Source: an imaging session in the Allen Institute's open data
# A motor cortex neuron that was meant to earn water, and fired when the water came

For eleven minutes, one neuron in a mouse's motor cortex controlled a water spout. The brighter the cell's calcium signal, the faster the spout approached. The mouse collected 47 rewards in 55 completed trials, which looks like successful control of a single neuron.

The cell's activity says otherwise. It was less active during the task than at rest, and it ignored the start cue. Its most dependable burst came a third of a second after the water was released, too late to earn anything. That burst was largest when the cell had also been active just before the reward. Most of the bursting cells recorded around it grew quieter over the first three minutes, and as a group they were quieter still during each drink. The session shows how a small sample of excitatory cells behaves around reward, in a case where the animal had little reason to learn.

## The circuit and the task

Layer 2/3 of motor cortex is a recurrent network of excitatory neurons, held in check by local inhibition. It combines input from sensory cortex, frontal cortex and thalamus, and drives the deeper neurons that carry motor commands. Learning from reward poses it a problem: reward is a single event for the whole animal, but only a few neurons may have caused it. A brain-computer interface makes that problem concrete, because the experimenter decides which neuron is responsible. In published work with this task, mice raised the activity of that "conditioned neuron" about twofold within 40 trials, while most neighbours changed little (Daie and colleagues, 2026, bioRxiv preprint).

This mouse was a four-month-old, water-restricted female whose earlier training is not recorded. Neurons with a history of expressing the glutamate transporter gene Slc17a6 (VGLUT2) carried the calcium indicator XCaMP-G, so the cells are presumed excitatory. Twenty hand-picked cells were followed 120 micrometres deep in primary motor cortex, in upper layer 2/3, at 58 frames per second, with about a fifth of the task's frames missing. The recording covered 81 seconds of rest and then, after a pause of several minutes, the task. The cells also carried the light-gated channel ChRmine, but no photostimulation was logged.

Each trial began with the spout withdrawing and a tone. Whenever the conditioned neuron's brightness exceeded a threshold, the spout stepped forward. Thirteen steps, about 6 millimetres, had to be completed within 10 seconds, and the next lick then released water. The spout followed the cell closely, with steps trailing peaks in its signal by about 50 milliseconds throughout the session.

"Burst" below means a distinct calcium transient, presumably a short group of spikes. Isolated bursts in the conditioned neuron lasted only about 0.15 seconds at half height. That is brief enough to separate activity just before a reward from activity just after it.

## The conditioned neuron answers the reward

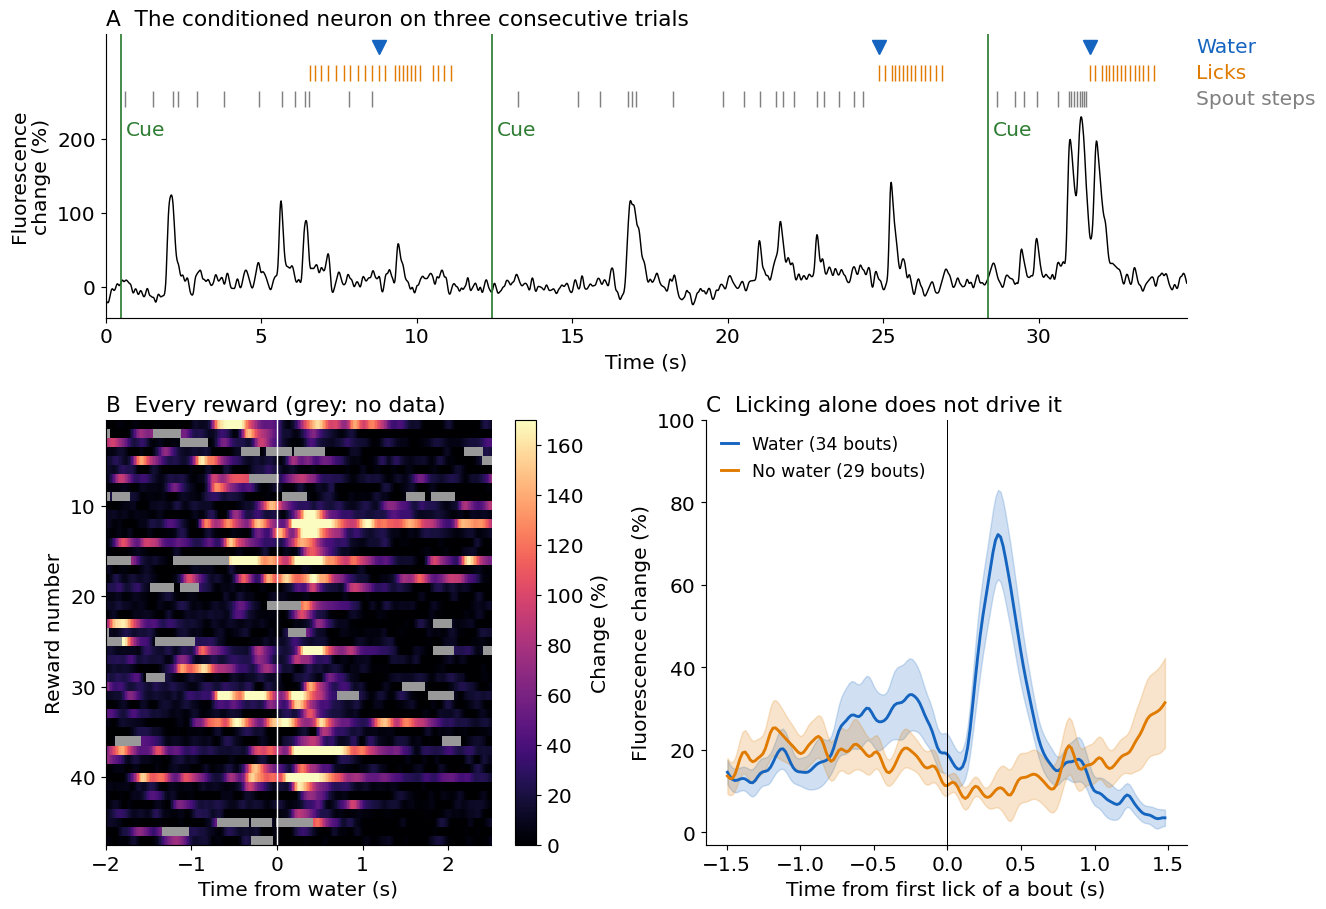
The conditioned neuron burst between 0.15 and 0.65 seconds after 35 of the 47 rewards. That is 74%, against 20% for randomly placed windows of the same length. Its average signal began to rise about 0.14 seconds after the water valve opened, peaked at 0.34 seconds at 89% above baseline, and had subsided by about 0.7 seconds. The mouse typically went on drinking for two seconds or more, so the cell marked the start of the reward and did not follow consumption.

A cell that moves the spout is bound to be active shortly before rewards, and its fading signal could pass for a reward response. Here, however, the signal dipped around the moment of reward and then rose afresh. On 16 trials the mouse waited more than 1.5 seconds after the spout arrived before collecting. On those trials a burst followed the water 11 times, and followed the spout's arrival only twice.

Licking alone did not explain it either, because the mouse often licked too early and got nothing. Bursts followed 23 of 34 lick bouts that began with water, but only 4 of 29 dry bouts (p < 0.0001). Among dry bouts that began with at least two quick licks, the count was 2 of 17.

The response survived allowing for measured brain movement, and it was far too large to be a background glow shared by the field. Averaged over the response window, the cell was brighter than during the approach by 49% of its baseline. Six other cells rose significantly at about the same time, but only by 4 to 14%. Those small rises could partly come from surrounding axons and dendrites.

What the cell detects remains open. Water on the tongue, the sound of the valve and a change in mouth movement all coincide. Indeed, the lick rhythm changed at just this time: the gap between the second and third licks was 0.23 seconds, much as in dry licking, and then shortened to about 0.12 seconds. The cell could belong to the switch from probing to drinking.

Other work supplies a plausible route for reward itself. Reward rapidly recruits VIP interneurons across the cortex, and these release excitatory cells from inhibition (Szadai and colleagues, 2022, eLife). Excitatory cells in motor cortex also respond to reward, particularly when it is new (Lee and colleagues, 2022, eLife). No interneurons were identified here, so that route is a hypothesis.

## The reward burst is larger when the cell has just been active

The response varied strongly with the cell's own recent history. When the neuron had burst in the 0.6 seconds before the water, it burst again after 25 of 28 rewards, and its signal averaged 96% above baseline. When it had been quiet, it burst after 10 of 19 rewards and averaged 24%.

Some of this is expected, since this cell's bursts tend to cluster. But at moments with the same preceding activity and no reward, the corresponding averages were only 32% and 13%. Reward therefore added about 64 percentage points to a recently active cell and about 11 to a quiet one (p = 0.0006 for the difference).

Reward seems to amplify what the cell is already doing. A brief release from inhibition would act this way, with its greatest effect on a neuron that is already being driven. It is tempting to guess that such amplification could mark the neurons that were active just before success, which is the information a learning rule needs. Two simpler accounts remain. Calcium indicators can respond disproportionately when calcium is already raised. The response was also larger when the mouse collected the water promptly (rank correlation −0.39 with waiting time), so engagement could raise activity on both sides of the reward, although waiting time alone did not account for the difference.

There is a hint that the timing shifted with experience. Over the first ten rewards, the signal was on average 14 percentage points lower just after water than just before it. Over the later rewards it was 40 points higher. This dividing line was chosen by eye, and allowing for that choice leaves weak evidence (p = 0.04). The size of the response alone showed no reliable change, and a burst followed even the very first reward. The session cannot show that conditioning created the response.

## The neuron did not become a better controller

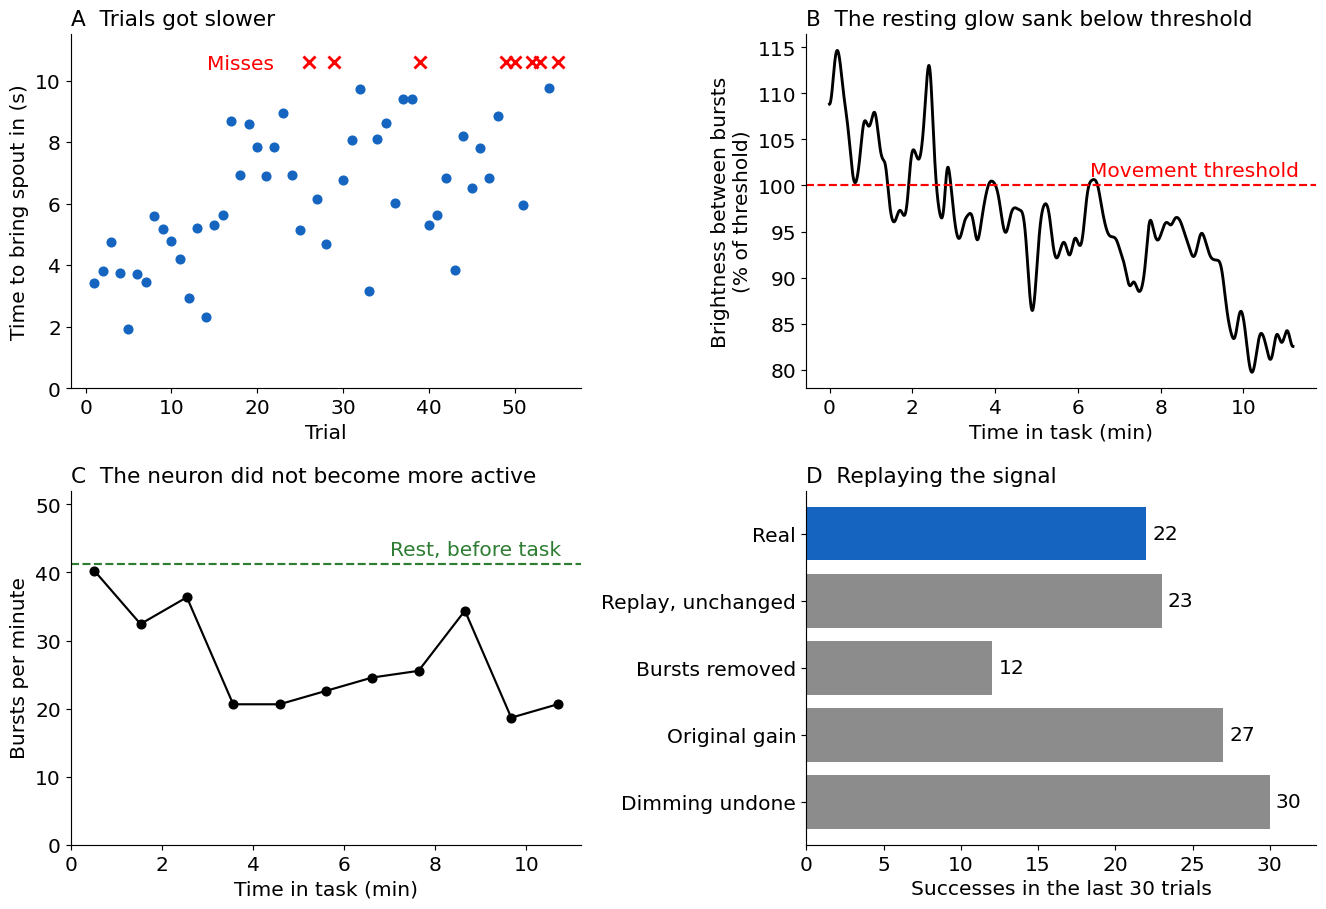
Performance worsened. The spout took a median of 3.8 seconds to arrive in the first 15 trials and 8.1 seconds in the last 30, counting misses as the full 10 seconds. The first 25 trials all succeeded, whereas five of the last seven failed.

The conditioned neuron produced 41 bursts per minute at rest, 38 during the first 16 trials and 23 thereafter. It showed no response in the second after the tone, which may reflect how it was picked: the published protocol chooses cells with weak responses to the start of a trial. Nor did bursts become steadily more likely as a trial went on. Its burst rate within trials recovered somewhat after the task was made harder, from about 14 per minute in trials 17 to 25 to about 26 in the last 15. That trend was of borderline significance and never regained the opening rate.

The recorded signal can be replayed through the rule that moved the spout, to ask what would have happened under other conditions. An unaltered replay reproduced 54 of the 55 outcomes and closely matched the arrival times (correlation 0.97). When trials were started at random moments nearby, the replay earned about 49 successes (95% range 45 to 52), compared with 48 at the true start times. The cell gained nothing from the timing of its activity. Its resting activity, recorded before the task began, would have succeeded from every starting point tested, typically in 4 seconds even at the hardest setting used.

The mouse was nonetheless taking part. It licked the approaching spout before arrival on 33 of the 47 successful trials, and typically collected the water half a second after the spout arrived. It appears to have understood the spout without gaining control of the neuron.

## Half the spout's movement needed no burst

The likely reason is that the task barely distinguished a bursting cell from a quiet one. The movement threshold lay within the flicker of the cell's resting brightness. Between bursts the spout still advanced at 1.2 steps per second, compared with 3.9 during bursts. Because quiet periods filled three quarters of trial time, they supplied 48% of the steps (45 to 55% with looser or stricter definitions of a burst). That flicker changed almost independently from one frame to the next, as measurement noise does, although it may hide single spikes. With every burst removed, the replay still won all of the first 25 trials.

Two things then made the task harder. The experimenter lowered the gain, meaning the spout's speed for a given brightness, first around trial 17 and again by trial 26, by 24% in all. Meanwhile the cell's brightness between bursts fell by 23% from the first minute to the last, sinking below the threshold. All 20 cells dimmed, by a median of 15%. Bleaching, a sideways drift of a few micrometres and declining background activity could each have contributed.

Of the last 30 trials, the unaltered replay won 23. Restoring the original gain raised that to 27, and undoing the dimming alone raised it to all 30. Removing the bursts lowered it to 12, so the neuron's firing did matter by the end. Dimming and lower gain are enough to explain the late failures, although the mouse may also have been losing interest. It took fewer licks per reward as time passed, and left its last two rewards waiting for 18 and 5 seconds. A reasonable interpretation is that early rewards came whatever the neuron did, and that the session ended only about six minutes after the first miss.

## Drinking suppresses more cells than it recruits

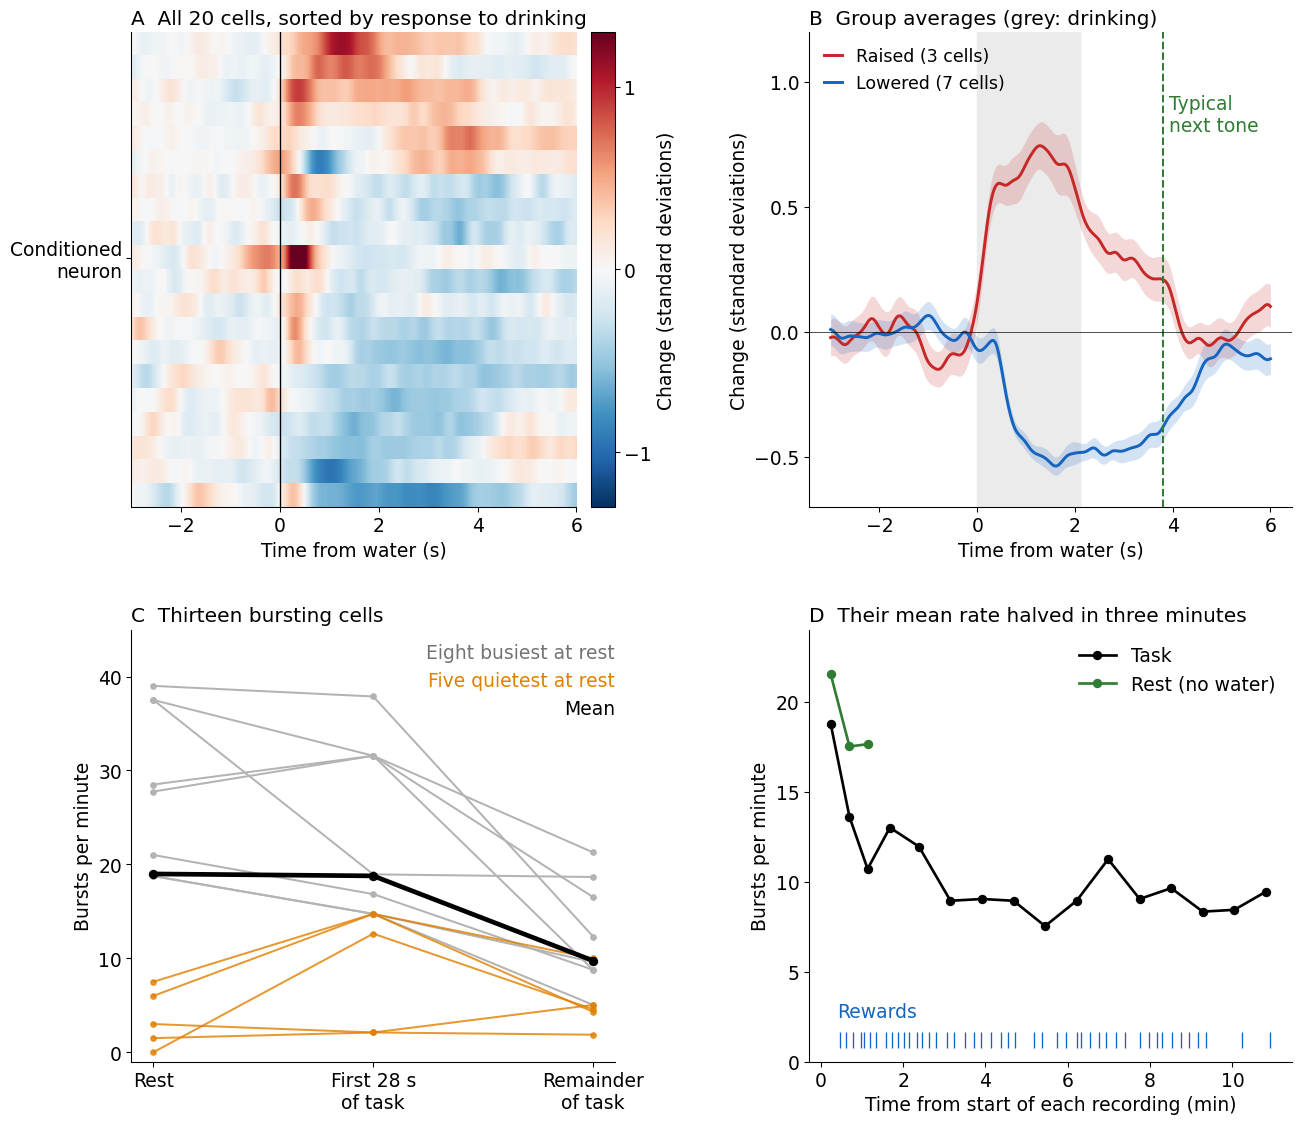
After the brief response to water, the population divided. Between 1 and 2.5 seconds after reward, seven of the 20 cells were significantly less active than during the approach, and three were more active. The seven dimmed by 6 to 25% of baseline, and as a group they took until about five seconds after reward to recover. One of the three had produced no bursts at all during rest. It burst 16 times per minute during drinking, against 5 while the spout approached.

This pattern was repeatable. Across cells, the drinking responses in the first and second halves of the session correlated at 0.82, and the same ten cells kept their direction of change in both.

Brain movement is a serious rival here, because the tissue shifts slightly with every drink and its position was measured only one to three times a second. Depending on how that movement is allowed for, three to six of the seven decreases and one or two of the three increases remain significant. Such allowances also remove real activity that accompanies drinking. Counting distinct bursts is less sensitive to small changes in brightness, and it supports a real suppression. The 13 cells with clear bursts, taken together without selecting for their response, produced 110 bursts during drinking where 162 were expected by chance. The suppression is probably neural, but its size in any one cell is uncertain.

The tone had much less effect than the water. Only one cell rose significantly in the second after it. Several rose over the next two seconds, but most were among those suppressed by drinking, and the tone typically came only 3.8 seconds after the last reward. What looks like a response to the start of a trial may largely be recovery from that reward. One possible mechanism is that drinking engages a small group of neurons while local inhibition, or the stilling of other movements, quiets the rest.

## Bursting halved over the first three minutes

A slower change ran through the session. By a stricter burst criterion applied to all cells alike, the 13 bursting cells averaged 19 bursts per minute at rest, and 19 again in the 28 seconds of the task before the mouse collected its first water. The rate fell to about 14 in the next half minute and settled at 9 to 10 after about three minutes, averaging 10 over the remainder of the task. The drop was not confined to drinking, since the rate was about 11 per minute while the spout approached. The other seven cells fluctuated without clearly separable bursts and are not counted here.

The eight cells that were most active at rest all slowed, by 31 to 74%, but the decline was not peculiar to busy cells. Measured from the opening 28 seconds of the task, those eight fell from about 25 bursts per minute to 13, and the five quieter cells fell in similar proportion, from 9 to 5.

One candidate cause is a change of state, from idle waiting to a repeated cycle of attending and drinking. But the first rewards also came soon after the microscope began scanning. The rest recording, with no water at all, showed a smaller fall of its own, from about 22 bursts per minute in its first 28 seconds to 18 afterwards. And when the mouse went 52 seconds without water late in the task, the rate stayed at about 9.

The cells could therefore have been settling after a burst of arousal, or adapting to the light. The imaging laser can weakly excite light-gated channels, and it progressively desensitises a relative of the one these cells carry (Russell and colleagues, 2026, Neurophotonics). Without measures of pupil size or body movement, or a longer rest, these causes cannot be separated. The conditioned neuron's own slowdown resembles that of its neighbours, and any learned increase would have had to work against this general decline.

## Each cell keeps its own role, with little shared fluctuation

The cells' patterns of activity around reward were fairly stable. The time course in the first half of the session matched that in the second with a median correlation of 0.60, and 13 of the 20 cells exceeded chance.

From moment to moment, however, they were almost independent. The average correlation between pairs was 0.03 during the task and about twice that at rest, and the strongest pair in the task reached only 0.21. The largest shared pattern carried 9.5% of the variance, against 6.8% expected from unrelated cells. The other 19 cells together predicted about 1% of the conditioned neuron's fluctuations in held-out stretches of the recording. Noise lowers all these figures, and twenty cells could easily miss its true partners. Within this sample there was no tight ensemble. The cells appear to share a weak influence from the reward cycle, and may take most of their drive from different inputs.

Little carried over from one trial to the next beyond the slow recovery from drinking. Once the session's trend was set aside, a fast trial did not predict another (correlation 0.05). No cell began a trial reliably differently after a miss, though only seven such trials were available. A large reward burst did not reliably speed the next trial either.

If that burst is a teaching signal, it taught nothing clearly measurable in eleven minutes. What this one mouse does show is that an upper-layer motor cortex neuron can respond within about 150 milliseconds of water delivery, whether to the water, the valve or the start of drinking, and that its answer is larger when it was active a moment before.

